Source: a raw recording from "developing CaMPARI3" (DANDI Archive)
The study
CaMPARI is a fluorescent calcium sensor that violet light converts permanently from green to red while calcium is high. It also dims reversibly on binding calcium. The authors expressed CaMPARI1 and candidate variants in mice with viral vectors and compared them by two-photon imaging of the living visual cortex.

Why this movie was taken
It is one of many recordings for that comparison, not chosen for what it shows. Mouse phpV11-1 (P60) carries CaMPARI1 variant 11, from a PHP.N-capsid virus injected retro-orbitally. Imaging was at 950 nm, 120 µm deep by the recording's name, during visual stimulation whose type and timing are not stored. Whether violet light was given in this clip is not stated. Left: fluorescence, darker when calcium rises. Right: the same area, showing the fall below each pixel's 85th percentile in the clip, in noise units (1 black, 10 white). The clip covers 0 to 59.6 s from the start of the recording, 0.4 s per frame, each averaging 12 raw frames, then smoothed. It is a 172-pixel crop of a 512-pixel field, enlarged twofold; crop and excerpt were placed using the authors' traces, so not at random. Scale unknown. Motion and bleaching are uncorrected; these, stray light, vessel shadows and noise can also appear on the right.

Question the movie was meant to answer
Does the variant's fluorescence change during visual stimulation, and if so where, when and in which direction?

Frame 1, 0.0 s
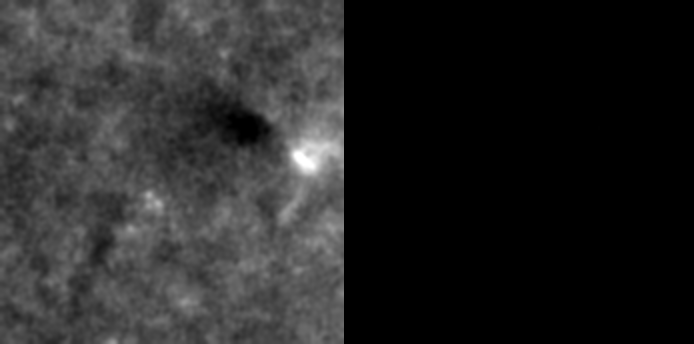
The tissue is upper visual cortex of a living mouse, probably around the layer 1 to layer 2/3 border at this depth, where dendrites and axons are densely interwoven around scattered cell bodies and capillaries. When visual input drives these neurons to fire, calcium enters through voltage-gated channels and synaptic receptors, binds the sensor's calmodulin and dims its green form; pumps and exchangers then clear the calcium and brightness should return. A visual response should therefore appear as a transient loss of fluorescence, and the recording asks whether variant 11 reports one.

For now the sensor sits near its bright, calcium-poor end throughout the field, since no pixel on the fall map is clearly below its own upper baseline. That fits quiet tissue, but bleaching alone would also make the first frame among the brightest. Diffuse, mottled fluorescence probably comes from neuropil. One intensely labelled compact structure with thin extensions is probably a strongly expressing cell body or thick process; its identity is uncertain, and its brightness mixes sensor amount with calcium state. The dark oval beside it and the fainter dark streak farther off are probably blood vessels or unlabelled cell bodies, so darkness in a single frame is not evidence of high calcium.

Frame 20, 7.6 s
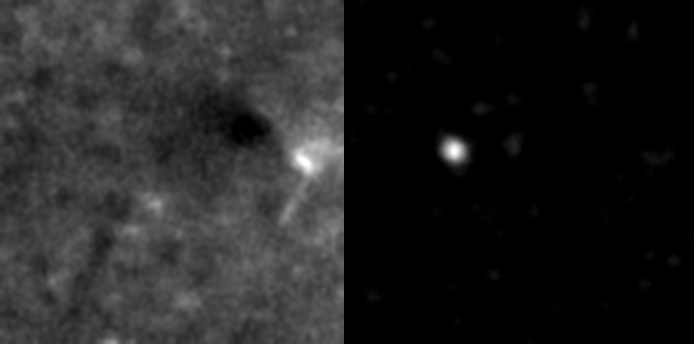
A small, compact patch of tissue, probably one neuron's cell body, appears to have entered a high-calcium state. The patch lies in unremarkable-looking neuropil, on the far side of the dark oval from the intensely labelled structure. It matches its surroundings at 4.0 s, starts to dim by 4.4–4.8 s, is about 13% below them by 6.0 s and stays almost that low to 7.6 s. A fall over a little more than a second that then holds suggests sustained or repeated spiking, with calcium entering faster than pumps and exchangers clear it, though slow sensor unbinding could also prolong the dimming.

The sensor also fades across the whole field, and faster earlier: it loses about 5% in the first 3 s, partly rebounds by 4.4 s, then slips back. The fall map hides this because its baseline lies below the opening brightness. A loss that is steepest as imaging begins is probably light-driven fading of the sensor, not calcium. The patch's dip is a separate event, because it is measured against its immediate neighbours, which do not share it, and the field shows no comparable displacement. A local change in blood flow or focus is less likely but not excluded. Without stimulus timing, the dimming cannot be assigned to a visual response rather than spontaneous firing.

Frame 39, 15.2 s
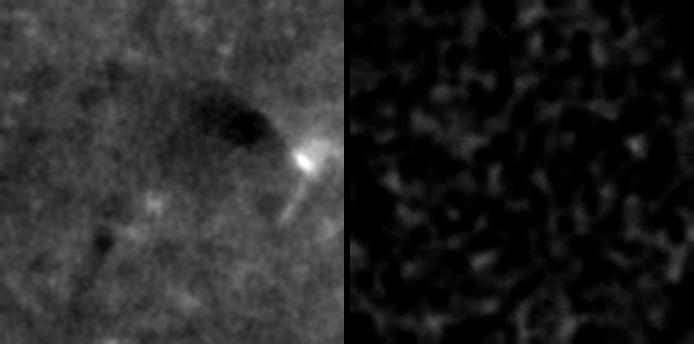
The active patch, probably one neuron's cell body, is leaving its high-calcium state, quickly at first and then slowly. Its dimming begins to lift at 7.6 s and is half gone by about 8.4 s, but nearly a third is still there at 10.0 s; the patch matches its surroundings again only at about 12.4 s. Probably its firing stopped or slowed, so pumps and exchangers caught up and calcium left the sensor, restoring its bright form. Recovery relative to its neighbours argues against local bleaching or conversion to red, which would be lasting losses. The decline of the dimming has a time constant of about 2 s. Purified CaMPARI1 releases calcium at 0.29 per second, a time constant of about 3.4 s (PMC6202339); this variant's rate may differ, but sensor unbinding could well shape the tail, so firing may have ended earlier than the brightness suggests.

Between 11.2 and 13.6 s a different change occurs: the whole field loses about 3% and has not regained it by 15.2 s. The loss is larger where the neuropil is brighter, as expected if sensor fluorescence is scaled down, by bleaching, less excitation or less collected light, and not if a background glow had been removed. Weak neuropil activity could contribute, but so uniform and lasting a drop is not evidence of a coordinated calcium response. The bright process shows no clear separate event.

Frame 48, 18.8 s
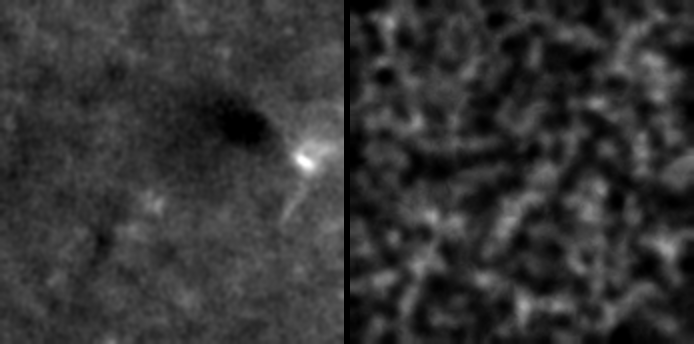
The neuropil loses roughly another 2% of its fluorescence across the field, and nothing marks this as a coordinated calcium response. Brightness eases to 16.4 s, recovers slightly by 17.6 s and then drops by 18.8 s. The loss scales the tissue's fluorescence fairly evenly, while the intensely labelled structure, its thin process and the dark oval keep essentially the same outline and position. A change in excitation or collected light, for instance more absorption by blood above the plane, would do this without reshaping anything. A small focus change or weak, distributed calcium entry in the neuropil remains possible; neither can be singled out.

An oblique band of dimming in the neuropil lengthens from 18.4 to 18.8 s. It could be an active dendrite, but it emerges together with the field-wide loss and may be only its patchy texture. A short streak near the bright structure dims at 16.4–16.8 s and recovers by 17.6 s; its drop, under 4% relative to its surroundings, is no larger than ordinary variation elsewhere. The patch that was active earlier stays level with its neighbours, with no second response.

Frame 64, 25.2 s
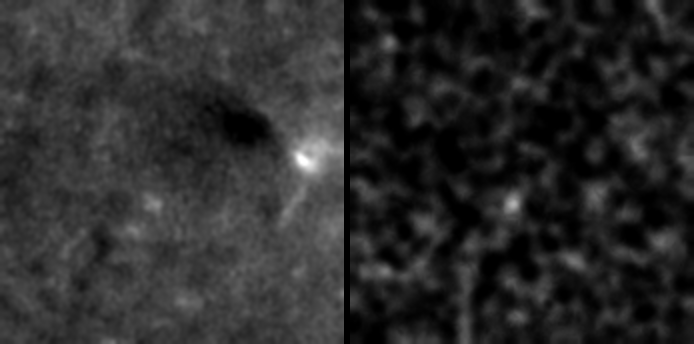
The neuropil regains much of its latest loss but not its earlier brightness. The field eases upward by 20.0 s, sags again to 22.8 s and climbs by 25.2 s, when it is still about 1% below its level at 15 s and nearly 4% below its level at 11 s. The dips are therefore reversible, which bleaching is not, but they ride on a lasting decline that bleaching could well explain. Weak, distributed neuropil activity is not excluded for the reversible part.

One small spot beyond the thin process, on the side away from the dark oval, dims briefly, most clearly at 23.2–23.6 s, and is level with its surroundings by 24.8 s. A short dendritic segment or small cell body taking up calcium could do this, but the dip is only about 4% and similar dips occur by chance at many places, so it is not good evidence of activity.

A second tiny spot, in the mid-field neuropil beside a brighter patch, dims at 20.8 s and again at 25.2 s but not between, also by no more than about 4%. The patch that was active earlier dips by about 4% near 19.6 s and recovers, close to the limit of chance and far short of its first event.

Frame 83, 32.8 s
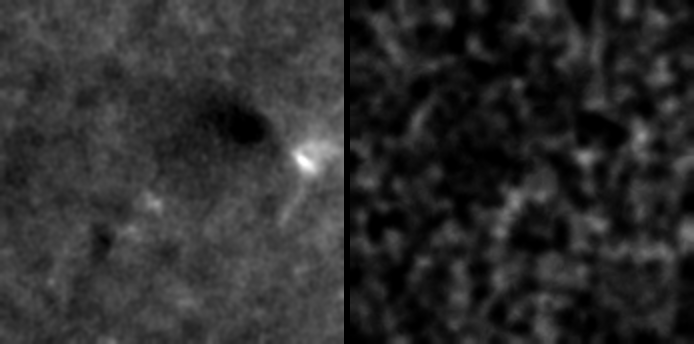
The neuropil shows no clear calcium response here. It brightens slowly to 30.4 s, when dimming is about as sparse as at any time since the drop near 12 s, yet the field is still about 2.5% dimmer than just before that drop. Part of the loss is therefore reversible and part is lasting; bleaching probably supplies the lasting part.

The tiny mid-field spot is still dimmed at 26.4 s, fades by 27.6 s and dims again near 30.8 s while its surroundings are fairly quiet. Intermittent calcium entry in a small process or part of a cell body could do this, but each dip is under 4% of local brightness, within ordinary variation. The spot lies on the flank of a brighter patch and is dimmer against its neighbours than in the first seconds, so slow fading or drift of that fluorescent patch may be what makes it recur.

By 32.8 s the field has lost about 1.5% again and the thin process stands out less from its surroundings. A slight change in focus could contribute, but the bright structure and dark oval do not clearly change size or place, so a general loss of excitation or collected light is at least as likely. The first active patch shows no clear second response.

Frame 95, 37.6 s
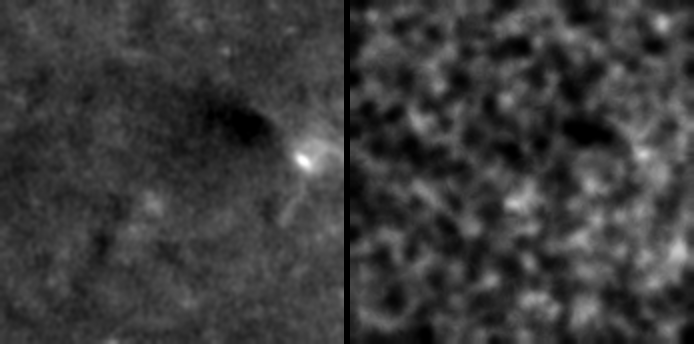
No neuron gives a convincing calcium signal in this interval. A small site beyond the thin process, where a spot also dimmed near 23 s, dips at 34.4–34.8 s and returns by about 36.0 s. A short burst in a dendrite or part of a cell body is possible, but the drop is less than 4% relative to its surroundings and dips of that size are common across the field by chance. The mid-field spot dims by less than 3% at 36.8–37.2 s, beside a brighter patch whose fading or movement could explain it.

The thin process loses about a quarter of its contrast between 34.4 and 36.8 s, while the neuropil's average brightness hardly changes after 35.6 s. Only then, by 37.6 s, does signal fall by a little over 1% across most of the neuropil. The dark oval looks somewhat longer at that moment. A thin fibre is sensitive to small axial movements, so a slight shift could fade it, although calcium entry in the process itself would also dim it. The field-wide loss follows later and is nearly proportional to brightness, which suits reduced excitation or collected light; weak neuropil activity cannot be separated from this.

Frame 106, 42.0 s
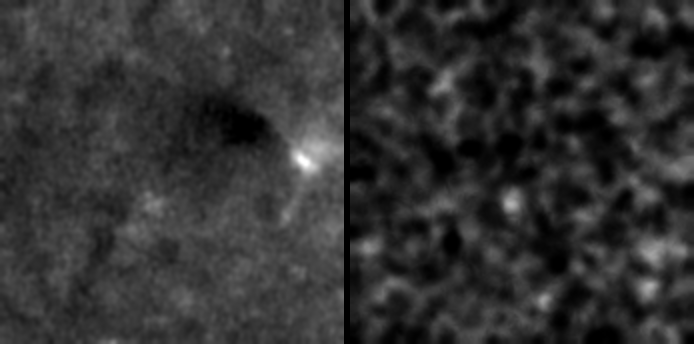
The neuropil slowly regains signal. The field reaches its lowest point so far at about 38.4 s, then brightens steadily by about 1.7% to 42.0 s, with no abrupt step. The bright structure brightens over the same interval, so a reversible change in excitation, focus or collected light remains the simplest explanation. The edge of that structure facing the dark oval dims at 38.4–39.2 s while the structure's centre shifts slightly away from the oval; so sharp an edge needs only a small movement to give this signal, so it is not evidence of calcium.

The compact site beyond the thin process, in the same place as before, dims by about 4% from 38.0 to 39.6 s and is level with its surroundings by 40.4 s. Calcium entry into a dendrite or part of a cell body is possible, but the dip coincides with the field-wide minimum and with this small movement, and is no larger than chance dips elsewhere.

The mid-field spot dims again from about 41 s and is about 2.5% below its surroundings at 42.0 s while the neuropil recovers. Its repeated appearance in one place is real, but each dip is too small to show that calcium entered a neuronal compartment; fading of the adjoining brighter patch is an equal candidate.

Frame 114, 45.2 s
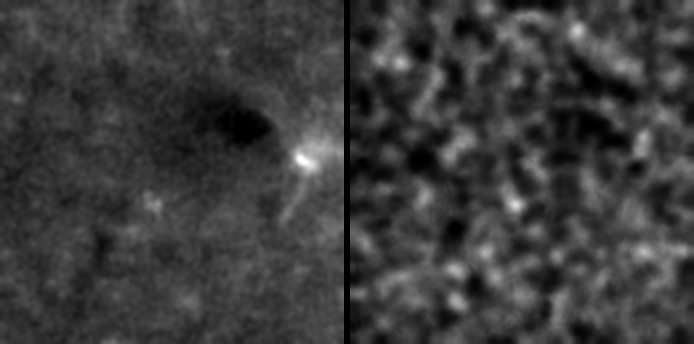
The neuropil first brightens further, then loses about 2% almost everywhere at once. The fall map is sparsest at 43.2–43.6 s, though the field is then still dimmer than near 30 s. Dimming creeps up at 44.0 s, spreads across most of the field by 44.8 s and persists at 45.2 s. The thin process loses about a fifth of its contrast at the same time, so a small focus change may contribute, but the other structures do not clearly move. Less excitation or collected light is the simpler cause; weak, distributed calcium entry cannot be excluded.

The mid-field spot returns to its surroundings' level by 42.8 s and is again slightly dimmer at 45.2 s, beside the brighter patch and amid the field-wide loss. A small neuronal compartment clearing and regaining calcium could do this, but changes of 2–3% are within ordinary variation, so neither the recovery nor the return adds much.

The first active patch, probably a cell body, dips by about 4% at 45.2 s. That is near the edge of chance and a third of the size of its first event, and it comes with the field-wide loss, so a second response is possible but not shown.

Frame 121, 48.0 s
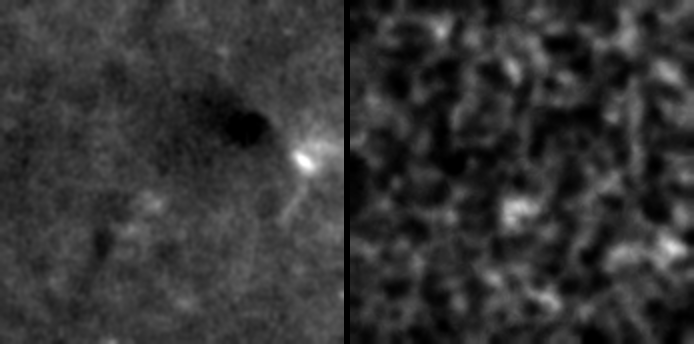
A small site at the mid-field spot stays dimmer than its surroundings, but this probably reflects a lasting loss as much as calcium entry. It is lowest at 45.6–46.0 s, nearly 4% down, and from 46.8 s holds about 2% down while the neuropil recovers. Repeated bursts in a dendritic segment or part of a cell body would keep calcium high like this. However, the spot has lost brightness relative to its neighbours since the start of the recording, and it sits on the flank of a brighter patch. Bleaching or slow drift of that patch would leave just such a persistent mark, and the 46 s dip on top of it is within ordinary variation.

The first active patch, about 4% down at 45.6 s, is level with its surroundings again by 47.2 s, so it shows no sustained second response. A site beyond the process tip looks dimmer on the fall map by 48.0 s, and a small spot across the dark oval from the bright structure dims from 47.2 s, strongest at 47.6 s. Both could be local calcium entry, but at 4% or less they cannot be told from chance. The field as a whole stays low to 47.2 s and then recovers by about 1%.

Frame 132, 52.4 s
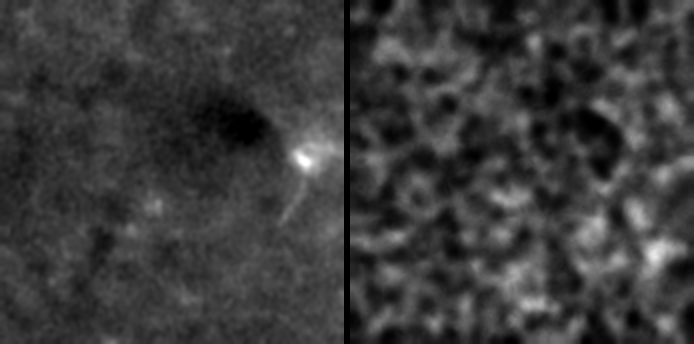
A compact site beyond the process tip dims most prominently at 49.2–49.6 s, narrows by 50.4 s and is level with its surroundings by 50.8 s. A small cell body or dendritic segment taking up and clearing calcium would fit, and the surrounding neuropil is recovering at the time. The drop is only about 4%, however, and lies a little to one side of where dimming appeared near 23 and 38 s. Given how many places could show such a dip by chance, it remains a weak candidate.

The mid-field site keeps its small, persistent deficit of about 2%, deepening to nearly 4% at 50.8 s and gone by 52.0 s. Separate bouts of calcium entry could produce this, since the field is quiet, but the change is no larger than the variation of ordinary neuropil.

The neuropil brightens to a plateau at 49.6–51.2 s, then loses about 2% by 52.4 s. The thin process and bright structure stay in place and the dark oval is, if anything, rounder. A change in excitation or collected light, or a slight focus shift, is likelier than network-wide firing, so the renewed 4% dimming beyond the process tip at 52.4 s cannot be called a second response.

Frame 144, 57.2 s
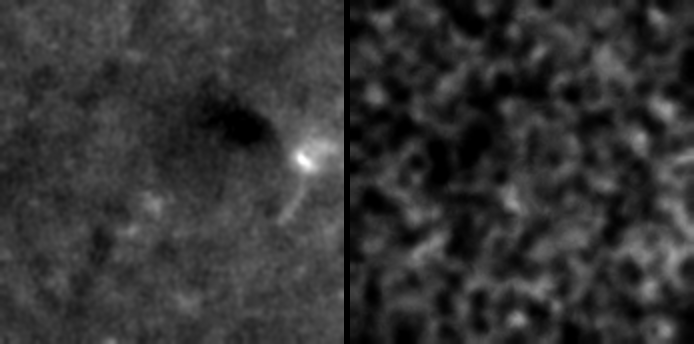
The neuropil stays dim for several seconds and then recovers, while no neuron gives a clear calcium event. The field remains at one of its lowest levels to 55.6 s and regains about 1.5% by 57.2 s. The thin process is faint at 55.2 s and recovers by 57.2 s, and the bright structure's centre shifts slightly and returns over the same seconds. Small tissue movement probably contributes here, along with any change in excitation or collected light.

The mid-field site is most intense on the fall map at 54.8 s, when it is about 3% below its immediate surroundings, and eases to about 1% by 57.2 s. Bursts of spiking or synaptic input into a dendritic segment or part of a cell body could do this. The map exaggerates the event, because the field-wide loss adds to this site's lasting deficit; the local change itself is within ordinary variation.

Another site farther from the dark oval, also over slightly brighter neuropil, dims at 53.2–54.8 s and fades by 55.6 s; both could be fluorescent structures moving slightly or losing light. The site beyond the process tip returns towards its surroundings by 53.6 s without a clear further response.

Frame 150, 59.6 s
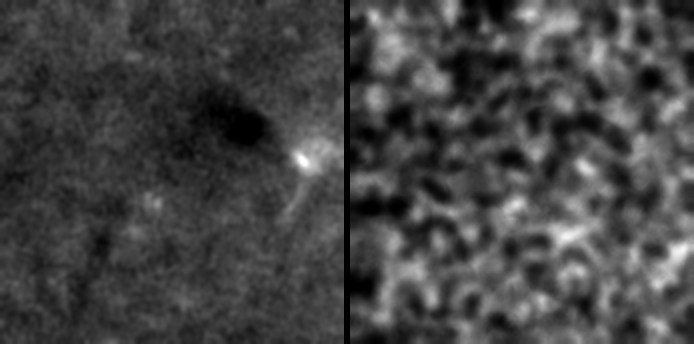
The mid-field site dims slightly again, by about 2.5% relative to its surroundings at 57.6–58.4 s, and is nearly level by 59.6 s. A dendritic segment or part of a cell body taking up calcium could do this while the neuropil is fairly quiet. Dips of this size occur throughout ordinary neuropil, however. What sets the site apart is that it has become lastingly dimmer than its neighbours over the minute, which suits bleaching or slow drift of the adjoining brighter patch better than repeated firing.

From 58.8 s the field loses about 2% by 59.6 s. The thin process does not fade with it and the bright structure keeps its place, so a general loss of excitation or collected light is more likely than a focus shift; weak neuropil calcium entry is not excluded, and network-wide firing is not shown.

The first active patch shows no clear second response, so its early dimming of about 13% and full recovery remain the only clear evidence in this clip that the variant reports calcium reversibly. Without stimulus times, even that event cannot be called visually driven.

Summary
Neurons that fire let in calcium, which binds CaMPARI1 variant 11 and dims it; as pumps and exchangers clear calcium, brightness returns. A compact patch, probably one neuron's cell body, began dimming at about 4.4 s, was about 13% below its surroundings from 6.0 to 7.2 s, was half recovered by 8.4 s and fully recovered by about 12.4 s, without a clear second response. No other site stands out. A mid-field spot and sites beyond the thin process dimmed repeatedly, but by 4% or less relative to their surroundings, no more than ordinary neuropil does by chance. The mid-field spot also grew lastingly dimmer than its neighbours, which suits bleaching or slow drift of the brighter patch beside it.

The whole field lost about 9% of its recorded brightness between the first second and 58 s, about half of that in the first 3 s. Another recording from this mouse, also from its start, fades early in the same way, while one taken late in another mouse's session does not, so this is probably light-driven fading of the sensor. On top of it came reversible field-wide dips of 1–2%, starting near 18, 37, 44, 52 and 59 s. They scale the tissue's fluorescence roughly in proportion, and structures shift only slightly and inconsistently, so changes in excitation or collected light are the simplest cause; small focus changes or weak neuropil calcium entry are possible.

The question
The movie answers this partly. The sensor's fluorescence probably does change with activity, downward and reversibly, in one place: the first patch, from about 4.4 to 12 s, while its neighbours did not share the dip. The mid-field spot and the sites beyond the process are not reliable responses, and the field-wide dips cannot be counted as responses. Local events smaller than about 5% would often be missed.

The movie does not show that vision caused any event, because stimulus times are missing. Brightness gave no comparable local increase to report, but the fall map shows only decreases, and the crop, chosen from the authors' traces, cannot show how common responses are.

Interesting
1. The first patch held its dimming for about 1.5 s, then recovered with a time constant of about 2 s. Purified CaMPARI1 releases calcium with a time constant of about 3.4 s (PMC6202339), so the sensor, not only the cell, may set the tail. I am confident in the event, less in the firing pattern. Simultaneous cell-attached recording would separate the two.

2. From onset to the end of its fast recovery, the event spans about 4 s. A related CaMPARI study showed gratings for 4 s in each of eight directions, with 4 or 8 s of grey between (PMC9871923). If the same protocol was used here, one event in a minute could be one neuron answering its preferred direction. Confidence is low, since the protocol is a guess and spontaneous firing could look the same. Stimulus-aligned repeats would test it.

3. Late field-wide dips began about 7 s apart (near 37, 44, 52 and 59 s), but the rhythm is weak over the whole clip. Slow vessel-diameter changes, body movement or a repeating stimulus acting on neuropil could cause it. Confidence is low. Recording vessel diameter, breathing and stimulus timing with a calcium-insensitive marker would test it.

